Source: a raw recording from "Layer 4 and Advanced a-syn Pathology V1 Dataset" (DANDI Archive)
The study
Alpha-synuclein preformed fibrils, which seed Lewy-like aggregates, were injected into mouse primary visual cortex (V1), and neuronal calcium was imaged there in living mice, in layer 4 at 3-6 months and in Thy1-jRGECO1a mice at 11-13 months after injection.

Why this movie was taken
It is one of many runs collected to follow V1 activity, here a spontaneous run (session spont02) in Thy1-jRGECO1a mouse 1159, 12 months after injection. The file does not say whether this mouse got fibrils or was a control. Two-photon imaging of jRGECO1a, a red calcium indicator in excitatory neurons, brighter when they fire; it does not label aggregates. Left: fluorescence, fixed contrast. Right: same field, dF/F above each pixel's 30th percentile in the clip, 0% black to +31% white; fine speckle is noise and embossed edges are tissue motion. The clip is 59.6 s, 150 frames about 0.4 s apart, from raw frames 162-761 of 3000 at 10 Hz. Four raw frames are averaged per frame, rigidly aligned (largest shift 7 px), and smoothed in time and space, so fast events are blurred. Bleaching is uncorrected; spatial scale is unknown; the view may be rotated or mirrored. The excerpt was not chosen for its content and may be uneventful.

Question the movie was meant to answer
What spontaneous calcium activity, if any, occurs in this V1 field during the minute, where and when, and can it be told apart from noise or tissue motion?

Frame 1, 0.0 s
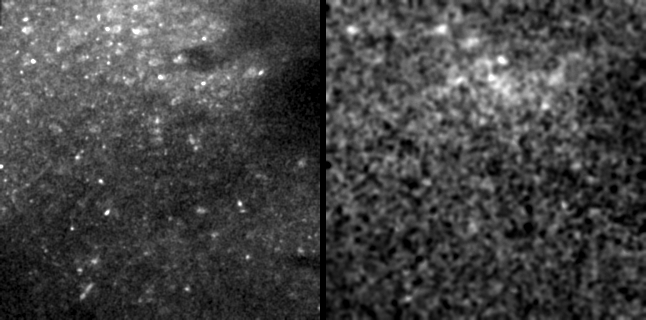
Excitatory neurons of adult mouse V1 carry jRGECO1a here, and spiking opens voltage-gated calcium channels, so calcium enters the cell, binds the indicator and brightens it. Somata report their own firing. The haze between them pools many dendrites and axons and so reports local population drive. With no stimulus set, activity would come from recurrent cortical circuits, thalamic input and arousal state. Alpha-synuclein fibrils might alter that activity, but this mouse's treatment is unknown and aggregates are unlabelled.

At the start, a patch of neuropil toward the brighter, more densely labelled end of the field sits above its own baseline, with a few compact brighter spots inside it, while the dimmer tissue elsewhere shows mostly noise. This is probably shared activity in local processes, perhaps with a few cells or dendrites, although a small focus shift could also lift a bright region; its time course should help decide. The sharp, bright puncta in raw fluorescence mostly lack matching dF/F signal, so brightness alone does not mean firing. Many are probably indicator stored in lysosomes, common with jRGECO1a, or age-related lipofuscin. The dark zone beside the patch is probably a blood vessel or its shadow, so its silence says little about neurons there.

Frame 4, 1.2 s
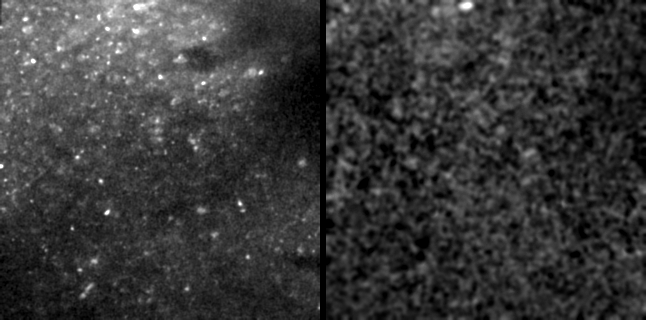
The shared neuropil activity is dying away: the raised patch in the densely labelled tissue halves, from about 15% to 7% above baseline, by 1.2 s and no longer stands out from the tissue around it. Its onset was before the clip. In other work Thy1-jRGECO1a signals halve in 110-180 ms after a stimulus [PMC6181368], so this slower fall probably reflects synaptic drive waning, not just indicator decay. The stable puncta keep their brightness and position meanwhile, so a focus shift explains little of it.

Individual structures follow their own timing. A compact, soma-sized spot in the bright tissue holds through 0.4 s, dims at 0.8 s and is nearly gone by 1.2 s, as a cell's decaying transient would be. Meanwhile another spot, close to the border of the field, brightens from 0.8 s and is strong at 1.2 s. It grows around an object already visible there at the start and the tissue is not sliding, so it is probably a neuron or dendrite starting to fire as its surroundings quieten.

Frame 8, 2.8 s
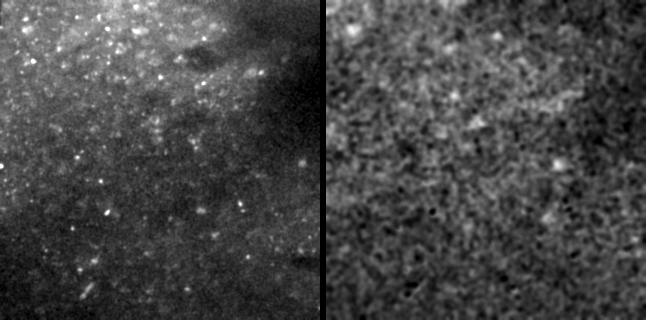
The local circuit passes from scattered, staggered signals to a broad, shared rise. The border spot fades by 2.0 s, so it made a transient of about a second. In the densely labelled tissue, a small focus brightens at 1.6 s, holds through 2.0 and 2.4 s, then weakens, while a larger, soma-sized neighbour peaks earlier and dims by 2.4 s. Such independent, multi-frame courses fit separate cells or dendrites firing.

Neuropil then lifts weakly at 2.4 s and clearly at 2.8 s, most in the denser half but also beyond it. Several compact sites, probably somata, stand out together, including one in the sparser half. Another is the soma-sized cell in the bright tissue whose earlier transient had ended by 1.2 s; it now brightens again, in raw fluorescence too, so one neuron is active twice within three seconds. Shared recurrent or thalamic drive, perhaps with arousal, could recruit these cells. A few stable puncta turn dark or edged at 2.8 s, so the tissue has begun to move, though their overall brightness has hardly changed and a focus shift would add little to the diffuse rise.

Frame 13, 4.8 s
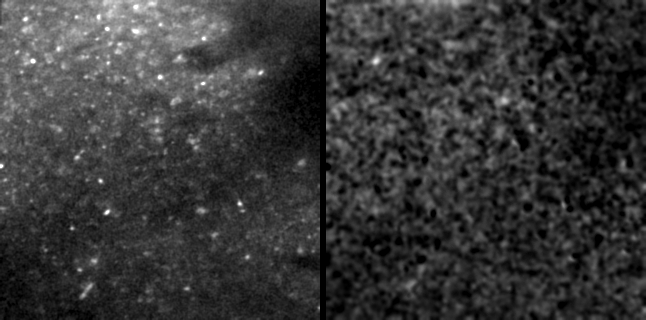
The circuit carries the shared rise through a burst of about two seconds, in which individual cells fire in turn, and then quietens. The soma-sized cell that fired at the start of the clip and again at 2.8 s peaks by 3.2 s and fades by 4.0 s. A second cell in that tissue switches on at 3.2 s and decays through 4.0 s. A third, nearer the dark zone, starts weakly at 3.2 s, reaches about 80% above its resting level at 4.0 s and has lost most of that by 4.8 s, leaving a faint ring. It brightens strongly in raw fluorescence while neighbouring puncta do not, so firing explains it better than motion. Its sustained rise probably reflects repeated spikes.

Neuropil stays raised in the denser half, spreads into the sparser half at 4.0 s, then falls broadly by 4.8 s. Stable puncta blur and dim by about 7% near 3.6 s and recover by 4.4 s, so the brain moved slightly during the event. This staggered recruitment on a shared background, with slight movement, favours arousal-linked or recurrent population activity. One small focus that appeared at 4.4 s outlasts the fall.

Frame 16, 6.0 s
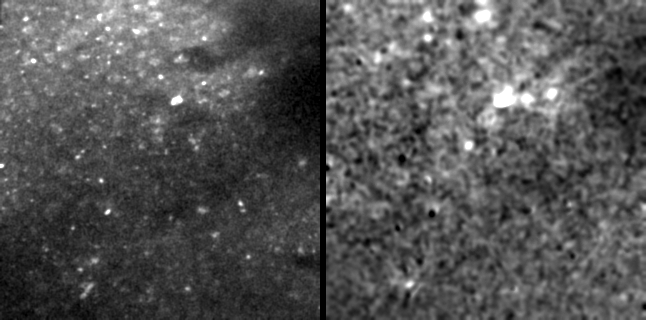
The circuit enters a second, stronger shared event within about a second of the first, led by the neuron that fired most strongly in the first. This soma in the densely labelled tissue, nearer the dark zone, had decayed to a faint ring at 4.8 s. It begins to brighten again at 5.2 s, saturates the display by 5.6 s and more than doubles its resting fluorescence at 6.0 s, while nearby puncta dim slightly, so a second burst of spikes is much likelier than motion. The lobe beside it at 6.0 s could be a proximal dendrite or an adjacent cell.

Two neighbours toward the dark zone, weak at 5.6 s, are strong by 6.0 s, as are several compact sites elsewhere in the dense tissue. Neuropil lifts at 5.6 s and across most of the field, including the sparser half, at 6.0 s. Common recurrent or arousal-linked drive probably recruits them; the early cell need not trigger the rest. In the sparser half a small spot lights beside a rod-like structure from 5.2 s, but the rod also gains paired bright and dark edges, so its source is unclear while the tissue is moving.

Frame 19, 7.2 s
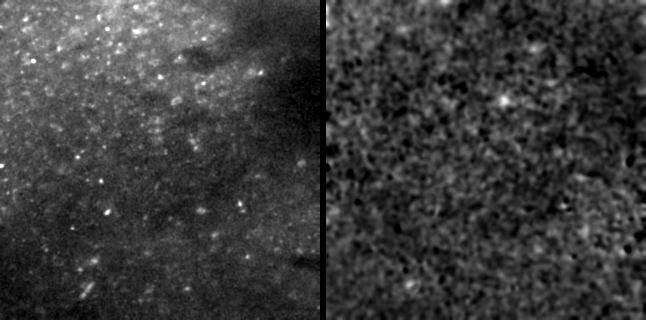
The second shared event ends, with most recruited cells falling quiet before the neuron that led it. The nearer neighbour toward the dark zone is weak by 6.4 s and gone by 6.8 s, while the farther one persists through 6.4 s. Other compact sites, including an isolated focus in the middle of the field, are also gone by 6.8 s. The leading cell stays saturated in dF/F until 6.8 s, but raw fluorescence shows it dimming from 6.0 s and fastest after 6.4 s, so its spiking had probably slowed or stopped and calcium was being cleared. By 7.2 s it is a faint ring with a dark centre, as expected for a soma whose indicator is excluded from the nucleus, which confirms it as a neuron.

Neuropil peaks at 6.4 s, is still raised at 6.8 s and drops across most of the field by 7.2 s, consistent with shared drive ending. The brain moves most at this point: stable puncta blur and lose nearly a fifth of their brightness by 6.8 s, then largely recover by 7.2 s. In other work, running in mice shifts the imaged plane in V1 by several microns [PMC7318612], so the mouse may have moved as the population fired, and some of the diffuse signal may be optical.

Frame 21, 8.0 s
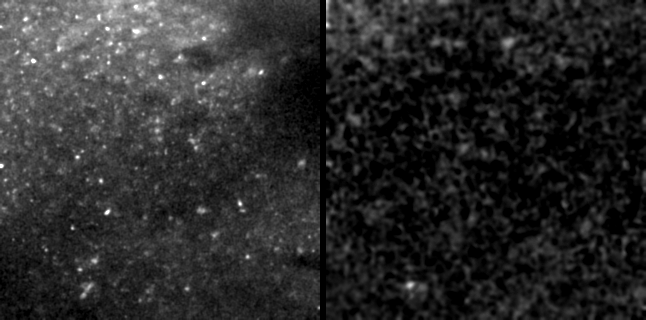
The local circuit goes quiet after the second shared event. The leading neuron, still a faint ring at 7.2 s, is indistinguishable from its surroundings in dF/F by 7.6 s. Its calcium has fallen to near baseline within about a second of its last saturated frame, with no sign of renewed firing. Neuropil drops across most of the field by 7.6 s and slightly further by 8.0 s, probably because shared drive has ended and calcium is being cleared. Stable puncta are sharp and back to normal brightness from 7.6 s, so the brain has settled and the last part of the fall is not a focus change.

One compact focus in the sparser half persists throughout. It is a small spot beside the rod-like structure rather than a change in the rod's own shape, and it outlasts the movement, so calcium in a small neighbouring process or bouton is now likelier than displacement, although a slow local shift is not excluded. At 8.0 s the most densely labelled tissue stays weakly raised, with a faint small focus near its edge. This could be residual or beginning activity, but is still close to noise.

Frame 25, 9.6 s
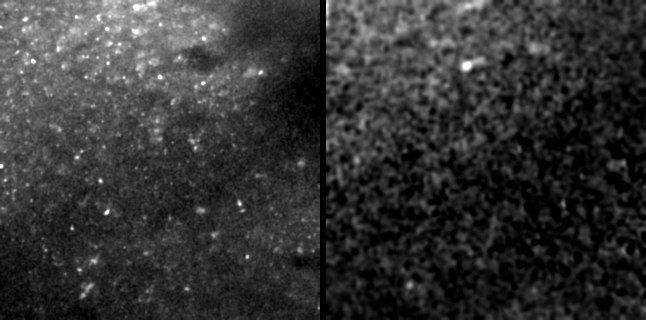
The densely labelled tissue becomes active again, but this time neuropil builds gradually and the sparser half is not recruited. The faint focus near the edge of the dense tissue strengthens at 8.4 and 8.8 s, then fades by 9.2 s, so it was beginning activity rather than noise. A second, smaller focus follows a similar course from 8.4 s and is gone by 9.6 s. These brief, separate signals fit a few cells or dendrites firing before population drive grows.

Neuropil lifts from 8.8 s and keeps rising through 9.6 s, while stable puncta keep their position and brightness, so shared synaptic drive explains it better than sideways motion or refocusing. At 9.6 s a compact structure inside it reaches display saturation, having been near baseline at 8.8 s, with a short tail. It is probably a neuron and proximal dendrite, or a dendritic segment, firing. The focus beside the rod-like structure weakens, and its source remains uncertain.

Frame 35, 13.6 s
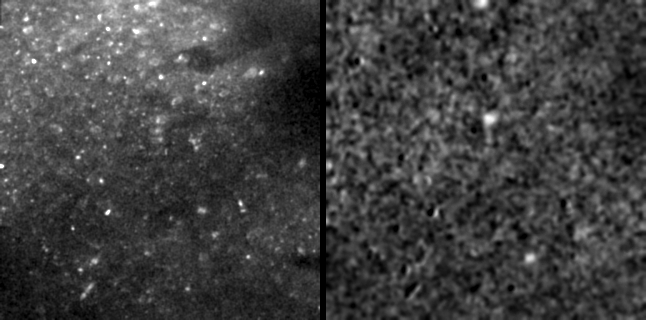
The dense-tissue network sustains its gradual shared rise for about two more seconds, then quiets, and by 13.6 s a different, field-wide rise appears. The tailed structure that saturated at 9.6 s is still strong at 10.0 s and mostly gone by 10.4 s, a brief transient, with a weaker return near 11.6 s that fits the same cell or dendrite firing again.

Single cells then take turns. One compact site flashes at 10.8 s. Another, nearer the dark zone, is strong at 11.6 s and decays through 12.8 s, as calcium clearance would produce. A third, weak at 11.6 s, peaks at 12.0-12.4 s, as neuropil is already falling, so its firing is not simply a readout of local population drive.

At 13.6 s three new foci stand out: one at the border, one mid-field with a short process, probably a soma and dendrite, and one in the sparser half. Shared drive could recruit them. Puncta gain dark edges because the tissue has slid sideways a little, but they stay as bright as before, and so small a slide cannot lift smooth neuropil. The rise also covers the dark zone, however, so light from other depths contributes to it.

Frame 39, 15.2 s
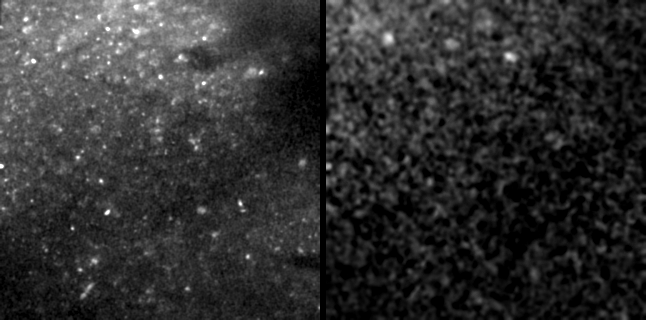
The circuit withdraws from the field-wide rise, leaving activity concentrated in the densely labelled tissue. The mid-field neuron and the sparser-half focus dim by 14.0 s and are nearly gone by 14.4 s, fast enough for brief transients being cleared. A compact site near the mid-field neuron lights at 14.0 s, holds at 14.4 s and fades by 14.8 s, so recruitment stays staggered.

The withdrawal is uneven: signal falls in the sparser half and the dark zone from 14.4 s, while dense-tissue neuropil holds through 14.8 s and drops only at 15.2 s. The dark edges on puncta fade as the tissue slides back, but the puncta do not change in brightness, so resettling explains little of this; waning drive and less light from other depths are likelier.

Against that fall, two soma-sized sites in the dense tissue emerge at 14.4 s. The one beside a small dark gap strengthens through 15.2 s, while the other is weaker and already fading. A third appears at 15.2 s. Cells brightening as the field darkens are probably firing, within weak local neuropil activity.

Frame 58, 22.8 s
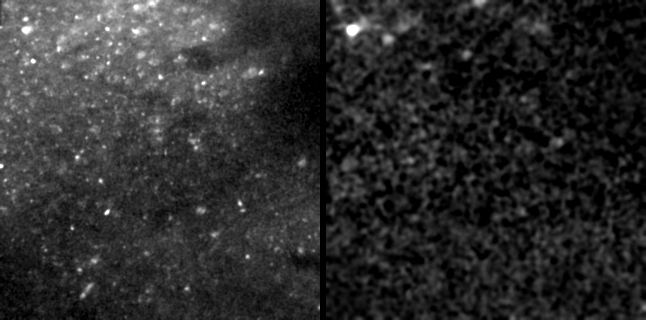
The circuit spends most of this interval with little shared drive, while isolated cells in the densely labelled tissue take turns, and then one neuron there fires strongly. The sites active at 15.2 s are quiet by 16.4 s and different compact foci appear at 16.4 and 17.6 s, with only weak neuropil. From 18.4 to 20.0 s a single soma-sized site brightens steadily, peaks at 19.6 s and then fades, against quiet surroundings. So slow a climb probably reflects a cell firing repeatedly without local population support.

By 20.4 s the dense tissue is at its quietest here. A faint, even lift follows across most of the field at 21.6 s, without clear somata; stable puncta do not change, so weak shared drive or light from other depths is likelier than refocusing.

At 22.4 s a soma-sized cell, close to rest at 22.0 s, saturates the display, and by 22.8 s it brightens strongly in raw fluorescence while nearby puncta hold steady, so a burst of spikes is likeliest. It is the neuron that was active at the start of the clip and again at 3.2 s. Its weaker neighbour was also active at 15.2 s. Neuropil is raised only slightly around them, so this is not a field-wide event.

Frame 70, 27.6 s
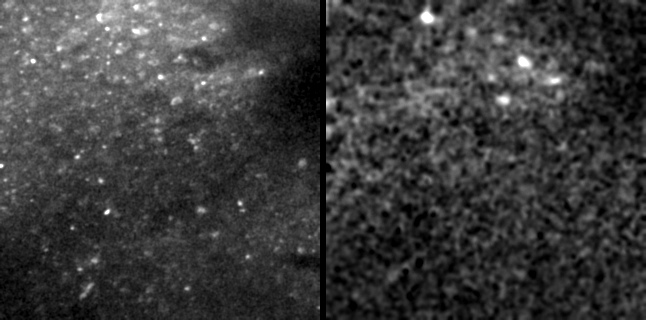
The circuit passes from sparse, staggered firing into a new broad event. The neuron that saturated at 22.8 s dims by 23.6 s and is near rest at 24.4 s, as expected once spiking stops and calcium is cleared; a weaker return around 25.2 s suggests more spikes. Meanwhile other compact sites in the dense tissue take turns over quiet neuropil. One builds from 23.6 to 24.4 s and is the site that peaked at 12.4 s; another, at 25.2 s, had shown a weaker transient at 16.4 s; a third is strong from 26.4 to 26.8 s. These are probably individual neurons or dendrites firing repeatedly, without strong shared drive.

By 27.6 s neuropil rises across most of the field and four sites are strong together. One is the ring-shaped soma that led the second event near 6 s, and another, close to the border, is a soma that also joined that event, so some of the same neurons are recruited again. A third is a small spot inside the dark gap that was also raised at 4.0 s. Stable puncta dim by about 4% and the rod-like structure gains dark edges, so slight movement accompanies the rise and may contribute to the gap spot.

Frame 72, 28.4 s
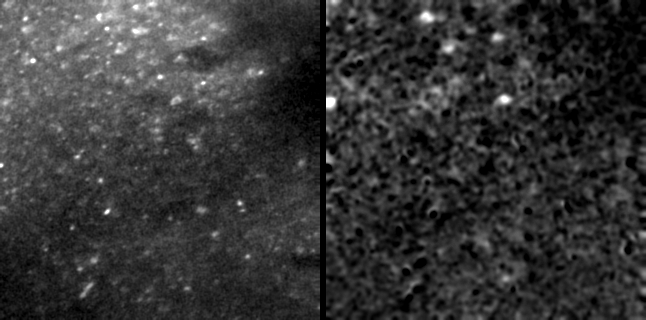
The local circuit's broad event peaks around 28.0 s and then contracts to a few cells and a patch of neuropil in the densely labelled tissue. Recruitment stays staggered. The ring-shaped soma strengthens at 28.0 s and has lost only about a fifth of its signal at 28.4 s, when neuropil has lost more than a third; a few later spikes or slower somatic clearance could sustain it, and a lag of one frame cannot separate them. The cell near the border peaks and begins to dim, while a compact site beside it lights at 28.0 s and weakens, and another appears only at 28.4 s, so cells or dendrites are still joining late.

The site nearest the dark zone fades within 0.4 s, and the spot in the dark gap by 28.4 s. A strong focus also grows at the very border of the field. Stable puncta blur and dim most here, by about 14% at 28.4 s, so the brain moves as the event peaks, as it did in the event near 6 s. A movement or arousal shift of the mouse probably accompanies the shared firing, and displaced tissue remains possible for the border and gap sites.

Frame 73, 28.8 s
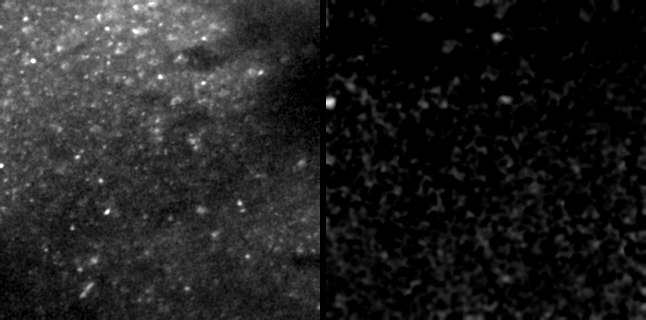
The local circuit's broad event now collapses: within 0.4 s neuropil falls to baseline or below across most of the field, and furthest in the densely labelled tissue that had been most active. Loss of shared drive and calcium clearance can account for the speed, because Thy1-jRGECO1a halves in 110-180 ms in other work [PMC6181368]. They do not by themselves explain a fall below the earlier resting level. Stable puncta are starting to regain brightness while the neuropil darkens, so the brain is returning to its usual plane; that return may remove some extra diffuse light, but it is not a loss of focus.

Individual cells fall unequally. The ring-shaped soma dims sharply in dF/F and in raw fluorescence, so its firing has probably stopped. The cell near the border and the compact site beside it are only faint, while another small cell or dendrite, nearer the dark gap, stays clearly raised. The strong border focus is also fading but still clear. Sustained firing could produce it, though tissue displaced across the edge could still explain it.

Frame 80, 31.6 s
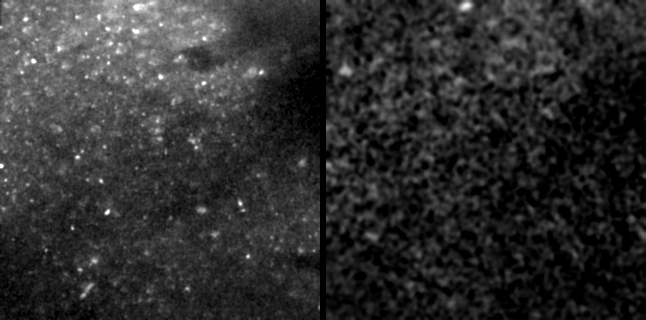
The local circuit falls to its quietest state so far, then slowly regains shared activity without a burst of individual cells. By 29.2 s nearly all remaining cell and neuropil signal is gone, and it stays low at 29.6 s. This fits a lull in synaptic drive after the broad event; stable puncta are back within a few percent of normal, so a focus shift adds little. The strong border focus is also gone by 29.2 s, as fast as the ring-shaped soma decayed, so its speed does not distinguish a cell's transient from displaced tissue.

Neuropil is lifting by 30.4 s and keeps building through 31.6 s, most in the densely labelled tissue. The gradual, regional rise with steady puncta resembles that near 9 s and suggests returning recurrent or arousal-linked drive. A patch beside the dark gap peaks at 31.2 s and softens, probably local processes active together. A compact site near the border strengthens from 31.2 s; it is the one that fired at 1.2 s, so the same neuron or dendrite is probably active again. Another site appears in dense tissue at 31.6 s and may be a cell beginning to join.

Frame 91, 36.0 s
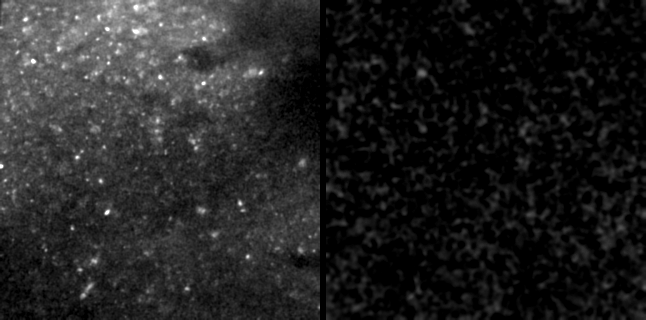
The dense-tissue circuit extends its gradual rise into a weak event with two humps, near 31.6 and 34 s, then returns to quiet. At 32.4 s neuropil is modestly raised in the sparser half too, and a compact dense-tissue site saturates the display. It did so from 32.0 s and is gone by 33.2 s, a brief transient at a site that also fired at 25.2 s, so one neuron is probably firing again. The site near the border seen at 31.6 s had already faded.

Other sites take turns. One beside the dark zone is bright at 33.2 s, in raw fluorescence too, and weaker at 33.6 s, which fits a neuron's decaying transient. Another appears at 33.6 s and remains faintly visible at 35.2 s while neuropil falls.

Raised neuropil is broad in the dense tissue at 33.6 s, but by 34.4 s is strongest at the end away from the dark zone, where a new focus lights. Drive may have shifted between local populations; stable puncta hold steady, so uneven refocusing is unlikely. By 36.0 s nearly everything is at or below baseline, leaving one faint focus: probably a lull in shared drive, perhaps deepened by bleaching.

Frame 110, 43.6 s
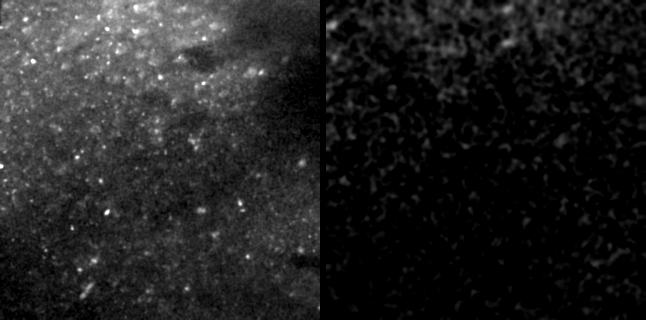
The V1 circuit stays in its longest lull so far: shared drive is largely absent through about 42 s, although a few sites still become active. In the densely labelled tissue, a focus near the border is faint at 37.2 s, clear at 38.4 and 40.0 s, and gone by 41.2 s. Two smaller foci accompany it at 38.4 s. From 39.2 to 40.0 s, peaking at 39.6 s, a soma-sized cell brightens strongly, in raw fluorescence too, over dark neuropil, and is undetectable by 41.2 s. It is the neuron that fired at 3.2 and 22.8 s, now active without local population support. A second site near the dark zone brightens with it. Different weak foci follow at 41.2 and 42.4 s, perhaps cells or dendrites.

By 43.6 s, neuropil rises modestly in the dense tissue, with three compact sites, one beside the dark gap, while the sparser half stays at or below baseline. This resembles the earlier local build-ups and probably marks returning recurrent or arousal-linked drive. At 41.2 s the dense tissue was the darker half, but stable puncta keep their brightness through this reversal, so local drive explains it better than refocusing.

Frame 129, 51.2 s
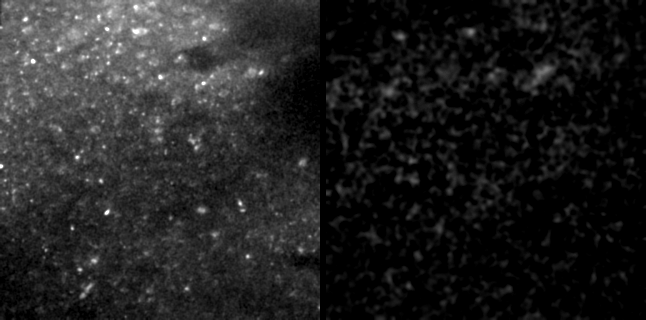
The circuit finishes the build-up seen at 43.6 s with one brief, weak event, then alternates between silence and faint lifts. At 44.8 s neuropil is raised over much of the field, including the sparser half, and a compact site in the densely labelled tissue, which had also fired near 24.8 s, saturates the display. A second site, between the dark gap and the dark zone, follows and peaks at 45.2 s. By 46.0 s all are at or below baseline while stable puncta keep their brightness, so ending drive and calcium clearance explain the fall better than a focus shift.

Faint, nearly uniform signal at 47.2 s, biased to the sparser half at 48.8 s, says little about drive. A pair of foci beside the earlier saturated site at 47.2 s are more probably cells or processes firing. After deep quiet around 49.6 s, both 44.8 s sites reappear at 50.4 s, peak at 50.8 s and fade at 51.2 s, as weak neuropil builds in the dense tissue. The second is now a larger patch, slightly displaced, so neighbouring processes may have joined. The brightening comes without any change in the puncta, so the same neurons are probably recruited again.

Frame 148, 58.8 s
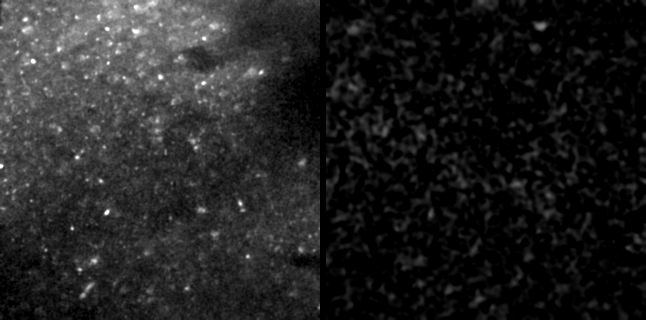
The local circuit completes the weak rise seen at 51.2 s, then ends the minute mostly quiet, with a few cells or dendrites active in turn. At 52.4 s neuropil is raised across the field, most in the densely labelled tissue, but also over the dark zone, so light from other depths probably adds to shared drive. By 53.6 s almost everything is at or below baseline.

Familiar sites then return. The one that saturated at 44.8 s fires a third time in this stretch, from 55.2 to 56.0 s. The tailed structure of 9.6 s brightens at 56.0 s, nearly saturates at 56.4 s and is gone by 57.6 s, another brief transient. The site between the dark gap and the dark zone also returns at 56.4 s, over a faint lift that is stronger in the sparser half. Different foci appear at 57.6 and 58.8 s over weak neuropil; the later one, beside the dark zone, was active near 33 s.

Over the minute, multi-frame transients that recur at the same somata are the firmest evidence of firing. The diffuse signal has sunk by about a tenth while stable puncta have not dimmed, so its later weakness reflects less activity or bleaching of the diffuse indicator, not focus drift.

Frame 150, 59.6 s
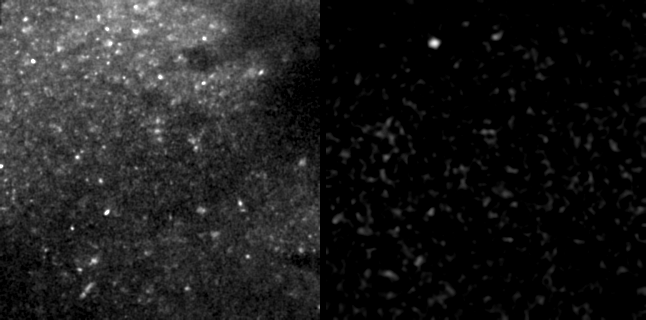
One cell becomes active while its surroundings fall quiet, so the minute ends as it often ran, with firing not tied to local population drive. A compact, soma-sized site in the densely labelled tissue, absent at 58.8 s, is clear at 59.2 s and close to display saturation at 59.6 s. It is the site that fired near 12.4 and 24.4 s and more weakly at 32 s, each time with a rise and a decay. It also brightens in raw fluorescence while neighbouring puncta hold steady, so calcium entering the same neuron during a few spikes is much more likely than motion or a focus change. The clip ends before any decay, and temporal smoothing blurs the true onset.

Meanwhile the weak neuropil signal of 58.8 s drops by 59.2 s, with the dense tissue mostly at or below baseline, probably from waning shared drive. The focus near the dark zone fades over the same frames, as a decaying transient would, and a different weak one emerges in the dense tissue at 59.6 s, still too faint to call firing.

